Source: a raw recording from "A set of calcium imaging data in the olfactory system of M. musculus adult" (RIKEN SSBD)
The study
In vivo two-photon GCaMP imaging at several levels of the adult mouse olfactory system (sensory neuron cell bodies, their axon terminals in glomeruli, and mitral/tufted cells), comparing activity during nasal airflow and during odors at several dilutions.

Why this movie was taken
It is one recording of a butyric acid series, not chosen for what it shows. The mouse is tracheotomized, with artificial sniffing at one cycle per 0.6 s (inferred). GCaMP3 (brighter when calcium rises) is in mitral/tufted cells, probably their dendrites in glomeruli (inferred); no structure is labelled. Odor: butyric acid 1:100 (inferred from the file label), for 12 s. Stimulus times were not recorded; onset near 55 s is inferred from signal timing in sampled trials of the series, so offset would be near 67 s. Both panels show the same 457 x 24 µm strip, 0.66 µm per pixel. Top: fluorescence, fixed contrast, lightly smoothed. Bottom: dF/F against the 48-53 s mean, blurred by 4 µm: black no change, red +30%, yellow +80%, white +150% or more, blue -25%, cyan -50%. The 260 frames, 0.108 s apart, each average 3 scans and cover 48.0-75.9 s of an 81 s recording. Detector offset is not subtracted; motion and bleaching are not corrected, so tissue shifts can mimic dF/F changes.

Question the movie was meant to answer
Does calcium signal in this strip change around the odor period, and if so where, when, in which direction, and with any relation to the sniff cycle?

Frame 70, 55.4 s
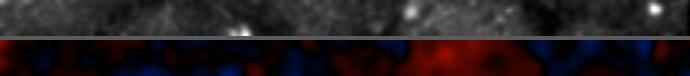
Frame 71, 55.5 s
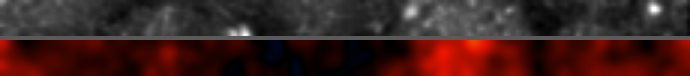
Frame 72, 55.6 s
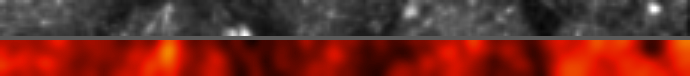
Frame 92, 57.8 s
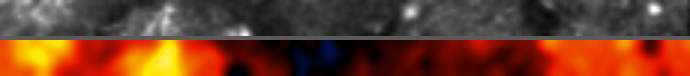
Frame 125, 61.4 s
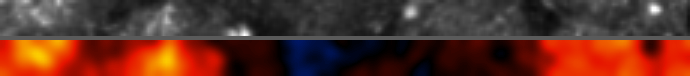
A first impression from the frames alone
Onset and offset look like mirror images: first to respond, weak in the middle, last to stop. Seen: this glomerulus leads at 55.4 s, reaches about 50% at 56.1 s, shrinks to about 16% over four sniffs, then has a second rise-and-fall envelope peaking near 70.6 s. Inference: a high-affinity input with an optimal concentration below 1:100 would be crossed once as odor builds and again as it clears. This would explain the early lead, the weak middle and the slow growth then wane. Depolarization block of sensory neurons or strong recruited inhibition at high dose are known routes to such a curve. The onset decline could instead be plain adaptation.

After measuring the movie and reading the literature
Glomerulus responds weakly during odor, strongly after it
In all four recordings of the same strong butyric acid stimulus, one glomerulus in one mouse olfactory bulb responds at first, sinks within about two seconds to a weak response, and then becomes about three to four times stronger once the odor stops, for at least eight seconds; why it does so is untested.

What cannot be answered comes first. The proposal is that this glomerulus prefers a dose below 1:100. The tests that would decide it, weaker doses, an odor trace and sensory-axon imaging, could not be run; only 1:100 movies opened.

What is seen is solid but narrow: one glomerulus, four of four repeat trials. It rises at odor onset to 0.8-1.25 dF/F, sinks within about two seconds to a flat 0.17-0.29, then rises to 0.64-0.84 after the odor, still sniff-locked when the excerpt ends. Subtracting flanking signal cuts the middle to 0.07-0.17 and leaves the post-odor response at 0.61-0.78. The strip jumps near offset in this movie, but three still movies show the same rise, bounded to this glomerulus.

'Mirror images' overstates it. The onset phase lasts under two seconds, the post-odor phase at least 7.4 s, and the first post-odor sniff already reaches 64-80% of plateau. 'First to respond' rests on a one-frame lead with ties in two movies, and the glomerulus peaks about 150 ms before region R on every sniff anyway, so the lead is poor evidence of sensitivity. 'Last to stop' holds, with the stop unseen.

Plain adaptation fails, because the response grows when odor is withdrawn. The post-odor volleys match those during odor (0.98-0.99) and not the pre-odor airflow signal (0.13-0.29), which suggests, without showing, residual odor drive. A dose optimum plus residual odor is my best guess, at about 0.5. Against it, regions B, C and R show little residual drive and no phase delay was resolved.

The nearest published result is persistent OFF activity in mouse mitral/tufted glomeruli (PMC13066794), attributed to released inhibition. That is the main rival, at about 0.25. Three measurements bear on it. The neighbors do collapse as this glomerulus rises. But their mean also falls 33-44% during the odor without lifting its plateau, and trials with weaker neighbors have a lower plateau. Region C, below baseline during odor, does not rebound. The second point counts equally against the inhibition version of my own account, so I no longer prefer inhibition over sensory-neuron block; saturated inhibition or unseen glomeruli keep both open. Rise-then-fall dose curves in such glomeruli are already known (PMC11908152).

What remains new is the combination in a single glomerulus, as one case. The source paper could not be read and may already plot it.

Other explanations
Figures are judgments; 2 is a sub-case of the leading account.
1. Circuit OFF response or after-image without residual odor, about 0.25. Seen for: persistent OFF activity is published (PMC13066794), and the A/B/R mean falls from 0.61-0.81 to 0.23-0.27 by the first post-odor sniff as G rises. After flank subtraction the mid response is small, so G is closer to a mainly-OFF glomerulus than I first wrote. Against: no graded recovery as neighbors decline during odor; region C, below baseline during odor, shows no rebound in 4/4, though slow drift in C is not excluded; 9-10 s sniff-locked decay.
2. Sensory-neuron block or acid inhibition at full dose, about 0.22. For: flat plateau independent of neighbors. Against: volleys persist at about half amplitude; OMP-positive neurons kept firing under repeated odor in PMC7198493. Needs axon imaging.
3. Airflow change after valve closure, about 0.07. Region R airflow modulation is lower after odor (0.096-0.119) than before (0.139-0.167), 4/4, and G's waveform differs from its airflow waveform. A residual-odor boost of airflow drive is not excluded.
4. Contaminant or second odor on switching, about 0.1: not testable.
5. Plain adaptation alone, under 0.05: fits onset, fails offset.
6. Motion, bleaching, display or averaging, under 0.02.

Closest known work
Nearest: PMC13066794 (opened in passages), persistent OFF responses in mouse M/T glomeruli, anticorrelated with ON responses, attributed to release of inhibition. Same: seconds-long post-odor activity in M/T dendrites. Differs: ON and OFF ensembles nearly mutually exclusive; here one glomerulus has a strong onset response, a weak middle and a strong sniff-locked post-odor response.
PMC11908152 (opened in passages): nearly half of M/T glomeruli rise then fall with dose, more so when sensitive. Differs: separate doses, other odors; no post-odor regrowth in the passages read.
PMC7198493: depolarization silencing of sensory neurons, mainly without OMP; mechanism only.
PMC9925048: locust receptor neurons with offset motifs, inhibited during odor.
PMC3578271: OFF cells around mouse glomeruli; interneurons.
PMC4219419: mitral cells occasionally show off-responses; none in nearly 1000 external tufted cell-odor pairs.
PMC8059884: diverse glutamate input dynamics, including slow return after offset.
PMC12236928: early glomeruli suppress later ones within a sniff.
PMC6666444: not available.
Left as new: only the combination in one glomerulus (onset burst, weak plateau, larger sniff-locked tail at unchanged phase), one case.

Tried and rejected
Rejected as causes: motion, display scaling, neighbor bleed-through for the post-odor rise; flank subtraction did lower the mid level. Not supported: stronger airflow after odor. Came out against graded inhibition from imaged neighbors: their within-odor decline and trial differences do not lift the plateau. Unresolved: mid-to-post phase shift, -16 to +37 ms depending on assumed sniff period. Not possible: other dilutions. The first script failed on a file-name clash, redone in a check. Movie 20 was cut off; its missing values used here come from checks.

